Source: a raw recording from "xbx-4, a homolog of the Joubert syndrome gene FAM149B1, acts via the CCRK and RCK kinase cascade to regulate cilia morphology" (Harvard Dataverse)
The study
The authors study XBX-4, the worm homolog of the Joubert syndrome protein FAM149B1, in sensory cilia. They film GFP-tagged XBX-4 in amphid, phasmid and AWA cilia of live wild-type and dyf-18 mutant worms (DYF-18 is the worm CCRK kinase).

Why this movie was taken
It is one of many time-lapses collected to make kymographs and measure particle velocities. The deposit includes recordings used for kymographs and others filed as not moving or discarded; which group this one belongs to is not stated, so movement should not be assumed. It shows the tail of a dyf-18 mutant at the phasmid cilia. Grey is GFP::XBX-4, expressed from the xbx-4 promoter (promoter and tag order inferred from the file name). Dendrites and tissue autofluorescence may also appear. Single plane, one channel (488 nm), 483 frames 0.301 s apart (0 to 145.0 s), 0.133 µm per pixel, no stimulus recorded. Age, immobilisation and body orientation are unknown. Display: light smoothing, fixed contrast, gamma 0.5 (brightest spots may clip), no bleach correction. The stack was probably motion-aligned, so shifting black edges and whole-image jumps or rotations can be artefacts.

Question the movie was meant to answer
Where is GFP::XBX-4 in the phasmid cilia of a dyf-18 mutant, and do any particles move along them, in which direction and how fast?

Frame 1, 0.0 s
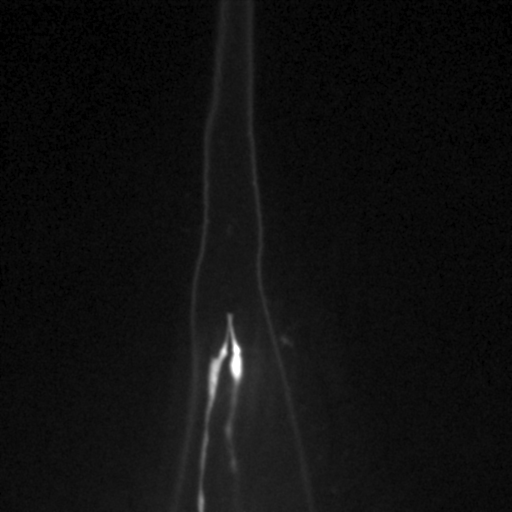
The phasmids are paired sensory organs in the worm's tail. On each side, the PHA and PHB neurons send dendrites backward, and each dendrite ends in a cilium that lies in a glia-lined channel opening through the cuticle. The ciliary base, with its transition zone, controls entry. In wild-type cilia, kinesin-2 motors carry intraflagellar transport trains toward the tip and dynein returns them. In other work, DYF-18 (CCRK) acts with the MAK kinase DYF-5 to regulate cilium length and this transport. Without DYF-18, does XBX-4 still enter the cilia, and does it travel along them?

Here two dendrites, probably one PHA/PHB pair, run toward the tapering tail tip, and their cilia converge distally as if entering a shared channel. GFP::XBX-4 is concentrated in swellings around the distal dendrites and ciliary bases, most strongly in one neuron. It is dimmer but clearly present along the thin cilia to their ends, so its entry is not completely blocked. The notch within the brighter swelling may mark the transition zone, but no base marker confirms this. The pile-up could reflect poor entry or export, high expression, or simply a larger dendritic volume. The faint flanking lines are probably autofluorescent cuticle. One frame cannot show whether XBX-4 moves.

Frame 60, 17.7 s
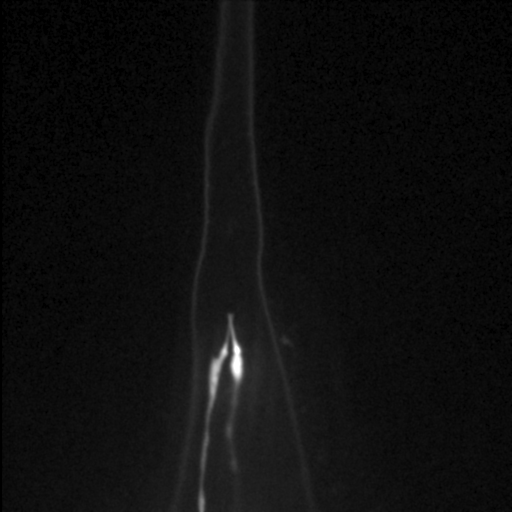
The phasmid neurons keep GFP::XBX-4 in nearly the same distribution over these 18 s: most remains in the distal dendritic and ciliary-base swellings, and less lies along the cilia. Neither swelling visibly empties into its cilium, and no bright packet builds up at a tip. The bead farther back on the brighter neuron's own, fainter dendrite also stays put, so it is more likely a local widening or a stationary deposit than a vesicle in transit.

A steady pattern does not mean that the molecules are immobile, since diffusion or balanced entry and exit could maintain it. In wild-type worms, intraflagellar transport runs toward the tip at about 0.8 µm/s in the middle segment and 1.2 µm/s in the distal segment, and returns at about 1.3 µm/s (PMC3112216), so a train would cross these roughly 5 µm of labelled cilium in a few seconds. Followed frame by frame, neither shaft shows such a train, although trains well under a tenth as bright as the shaft could hide here. Both neurons' cilia and dendrites and the dimmer neuron's swelling dim together by roughly 10 to 20%, as the cuticle does, so photobleaching explains this better than loss of XBX-4. The brighter neuron's swelling seems to hold steady only because it is still saturated.

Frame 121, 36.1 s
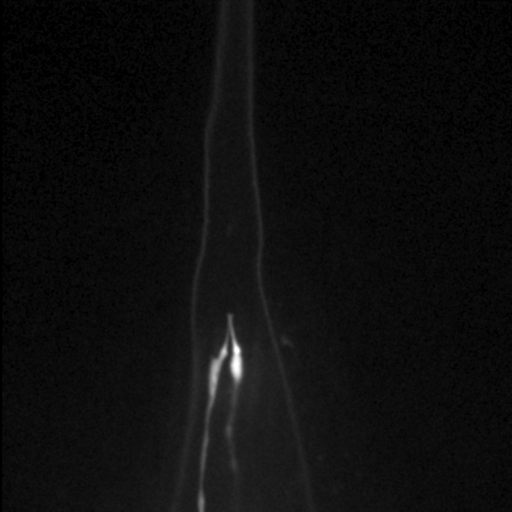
Both phasmid neurons still hold most of their GFP::XBX-4 just below the cilia, with no net shift into the shafts or toward the tips. Fading of the brighter neuron out of saturation now shows that its pool has two parts, a small distal bulb at the foot of the cilium and a larger swelling behind it. The dimmer neuron has a similar arrangement, a short distal bulb ahead of a longer swelling, so this probably reflects the shared anatomy of the ciliary base and dendrite ending rather than a random clump. The larger swelling may be the periciliary compartment, where cargo gathers before entry, but without a base or membrane marker the boundary stays uncertain.

The dimmer neuron's bulb and swelling, both cilia and both dendrites each lose about 15 to 20% of their signal in this interval, and no compartment gains, which fits photobleaching better than release of XBX-4 into the cilia. No train can be followed along either shaft from frame to frame, so any that run here carry only a small fraction of the XBX-4 in the cilium.

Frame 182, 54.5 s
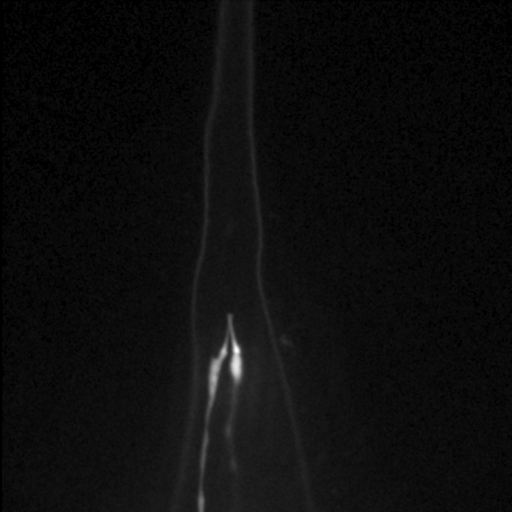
In both phasmid neurons, GFP::XBX-4 is densest in the small bulb at the foot of the cilium, rather than in the larger swelling behind it. As the brighter neuron's large swelling dims gradually, its bulb stands out as the brightest point, over a fifth above the swelling; the dimmer neuron, which was never saturated, has the same order. The bulbs are narrower yet brighter (about 0.7 µm across against 1.1 µm for the brighter neuron's swelling), so cell volume alone is unlikely to explain the signal. XBX-4 is probably retained or docked near the ciliary base, where pools of intraflagellar transport proteins are known to gather and trains to assemble (PMC11043347).

This does not mean that XBX-4 moved into the bulb, because display clipping hid the difference in the brighter neuron earlier. The brighter neuron's swelling, dendrite and cilium fade by about a fifth, more than most of the other neuron does, so bleaching, perhaps with a slight focus shift, is likelier than transport. Both cilia keep a dim, continuous signal without a train or tip build-up in any frame. XBX-4 is therefore still present along the shafts, mostly not in resolvable moving packets.

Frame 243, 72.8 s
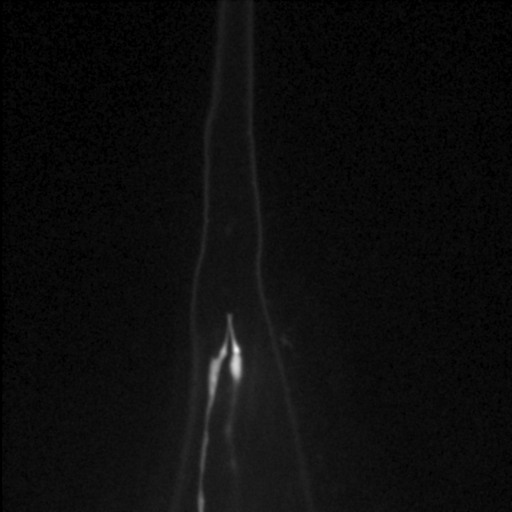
The phasmid neurons hold GFP::XBX-4 in the same arrangement through this interval, densest in the bulb at the foot of each cilium, weaker in the swelling behind it and weakest along the shaft. The brighter neuron's bulb, no longer saturated, stays distinct from its swelling across a slight constriction and about 1.3 times as bright while both fade. This contrast has now outlasted the few seconds a wild-type train would need to travel the cilium many times over, so the bulb is a lasting enrichment, from binding or from continual exchange at the ciliary base, rather than a passing cargo load.

The bulbs, swellings and proximal shafts of both neurons dim in step, by about an eighth to a sixth, without a matching gain elsewhere, which still favours bleaching. Because the whole field is illuminated, this fading cannot reveal how quickly XBX-4 exchanges between compartments; bleaching only the bulb or cilium would. The cilia show no change in visible length, no tip accumulation and no train running in either direction along the shafts, so any directed transport involves only a small part of the ciliary XBX-4.

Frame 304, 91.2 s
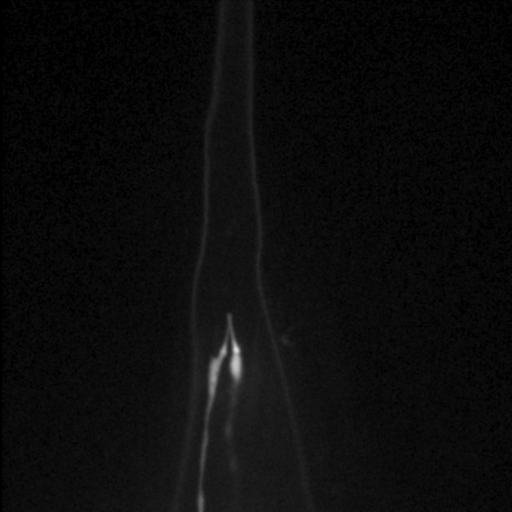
The phasmid neurons keep GFP::XBX-4 in the same order, densest in the bulbs at the ciliary bases and thinnest along the shafts, so this interval adds persistence rather than a new event. In the brighter neuron, bulb, swelling and proximal cilium all fade by about 15%. The cuticle outlines stay in place and about as sharp, making bleaching of GFP a better explanation than a large focus shift.

A lasting bulb need not be a static store: it could equally hold molecules that bind and leave quickly while others replace them. In the dimmer neuron, a faint denser patch within the swelling stays in place, and no packet leaves it toward the cilium.

Both cilia keep their visible length and a weak continuous signal without tip build-up. XBX-4 remains inside them without DYF-18, and no moving train stands out along either shaft, so if a fraction rides transport trains it is small compared with the pool that is spread along the cilium.

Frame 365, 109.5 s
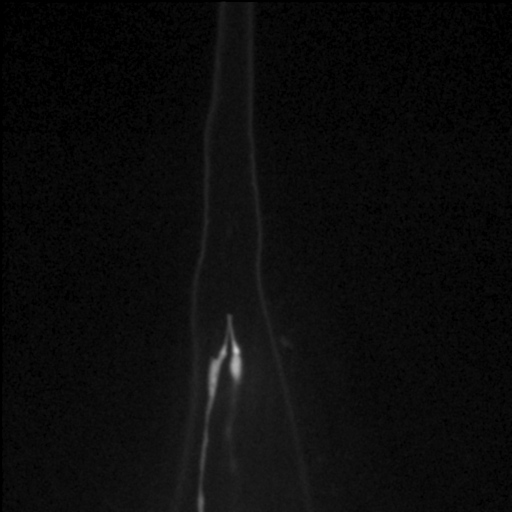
The phasmid neurons again hold GFP::XBX-4 in an unchanged pattern, with dense bulbs at the ciliary bases and weak shafts. The brighter neuron's bulb and swelling each lose about a sixth of their signal together, and the faint widenings along its dendrite dim in place. Neither cilium gains signal or changes visibly in length, so this still looks like bleaching rather than XBX-4 moving from one compartment to another. The dimmer neuron's swelling and dendrite fade by less than a tenth.

The two cilia run so close together distally that their signals merge. Even their combined GFP::XBX-4 is only about an eighth of the brighter bulb's level and a quarter of the dimmer one's, and no more than the two shafts would add up to, which argues against a large stalled pool at either tip. That matters because loss of the return motor, IFT-dynein, leaves transport particles piled up in short cilia (PMC3112216). Any train in this shared stretch could not be assigned to one neuron, but none stands out there or in the separate proximal shafts.

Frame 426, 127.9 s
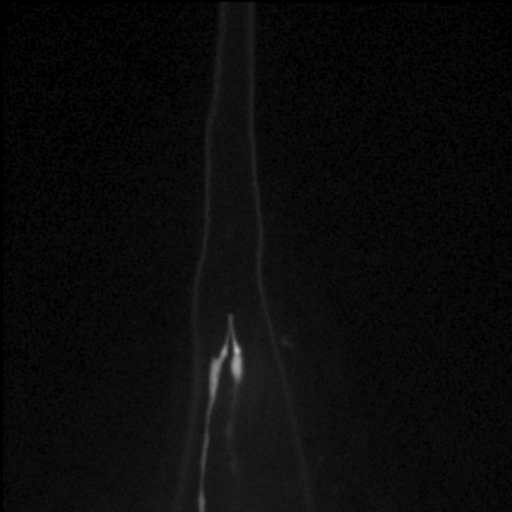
The phasmid neurons still hold GFP::XBX-4 in the same graded pattern, with the brightest bulb at the foot of the more intense neuron's cilium. That neuron's bulb, swelling and cilium fade by about a sixth and the dimmer neuron's bulb and swelling by about a tenth, while no region gains signal, so bleaching remains the simplest explanation. The cilia and swellings shift sideways together by about 0.1 µm, which is probably worm motion or imperfect alignment rather than transport.

Phasmid cilia are known to be only a few hundred nanometres wide, close to the limit of light microscopy, so they would look dim next to a bulb even at a similar XBX-4 concentration. The base therefore clearly holds more protein, but how much more concentrated it is there cannot be judged from brightness alone. The merged distal cilia show no growing pool, and no train can be followed along either shaft; by now the cilia are faint enough that only trains brighter than about a tenth of the shaft would have shown.

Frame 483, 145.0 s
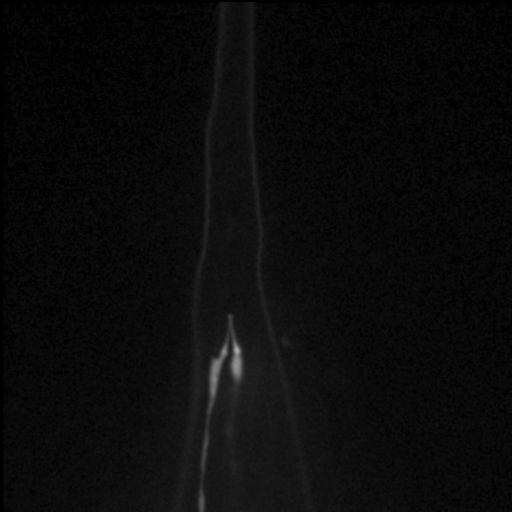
The brighter phasmid neuron ends the recording with GFP::XBX-4 arranged as before: densest in the bulb at the ciliary base, weaker in the swelling behind it, and continuous but dim along the cilium. In the dimmer neuron the bulb now hardly exceeds its swelling, because the bulb has faded more. The brighter neuron's bulb and swelling lose almost a fifth more without a gain in the shaft or at the merged tips, which again fits bleaching.

Over 145 s, XBX-4 thus occupies the cilia without DYF-18. It stays enriched at the base of the brighter neuron's cilium, probably through docking or continual exchange there, while the dimmer neuron's enrichment shrinks. No train runs along either cilium toward the tip or back, at any speed expected of intraflagellar transport, so most ciliary XBX-4 is spread out, diffusing or held, and any transported share is too small or too rare to see. The basal enrichment cannot be attributed to loss of DYF-18, because wild-type phasmid neurons also hold most XBX-4 below their cilia.

The constriction between swelling and bulb could be simply the end of the dendrite, with the transition zone at or beyond the bulb, or the transition zone itself; a base marker is needed to decide.

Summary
PHA and PHB phasmid neurons each end in a cilium whose base controls which proteins enter. Two neurons, probably one such pair, hold GFP::XBX-4 along both cilia without DYF-18, reaching about 5 µm beyond the basal bulbs, but most of it lies below them. At 0 s the brighter neuron's bulb and the swelling behind it are both saturated. As they fade, the bulb emerges, and once out of saturation (about 60 s) it stays about 1.3 times as bright as the swelling. In the dimmer neuron, never saturated, the bulb is also about 1.3 times its swelling at first but only about 1.06 times by 145 s. XBX-4 is therefore probably retained, or continually exchanged, near the ciliary base, though no marker identifies the transition zone. Signal falls throughout, to about 26 to 30% in every part of the brighter neuron and to about 30 to 50% in the dimmer one, with no matching gain in the shafts or at the tips. Bleaching probably explains most of this. The cilia do not visibly change length.

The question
Location is clear: GFP::XBX-4 fills the distal dendritic swellings, concentrates in bulbs near the ciliary bases and continues dimly along both cilia to their merged visible ends. The frames at 72.8, 109.5 and 145.0 s show the brighter neuron best, because at 0 s it is too saturated to separate bulb from swelling. Movement: followed at every frame, neither cilium shows a particle moving toward the tip or back, so there is no direction or speed to report. Artificial trains added to the recording at transport speeds were recovered at 10% of shaft brightness in almost every 18 s stretch, and at 5% once every 10 s over the whole movie in the brighter cilium, less surely in the dimmer one. Fainter or rarer trains, and diffusion, are not excluded. Two wild-type recordings also hold most XBX-4 below the cilia. The same test shows no tip-directed train in them; one of three cilium traces had a weak base-directed signal that alignment jumps could explain. Neither the basal enrichment nor the stillness can therefore be attributed to loss of DYF-18.

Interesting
1. The brighter neuron fades more than its neighbour, and its dendrite is down to 30% by 145 s. Its XBX-4 pool may be resupplied less, but that dendrite also broadens slightly while the cuticle stays sharp, so it probably drifts a little out of focus. My confidence in a biological cause is low. Z-stacks with a stable membrane marker, then bleaching one swelling, would separate these.

2. The dimmer neuron keeps more signal far back in its dendrite (about 50%) than in its swelling (39%) or bulb (31%). Fresh XBX-4 arriving along the dendrite could cause such a gradient, as could uneven focus or illumination. My confidence is low to moderate. Bleaching the bulb alone and timing its recovery would test it, and would also show whether the bulb binds XBX-4.

3. The dimmer neuron's swelling has a persistent blunt shoulder on its outer side, behind the bulb. It could be an enlarged periciliary membrane, a dendritic bulge or an overlapping process. The shape is clear but its cause is uncertain. A membrane marker in one cell, compared between wild-type and dyf-18 worms, would test this.

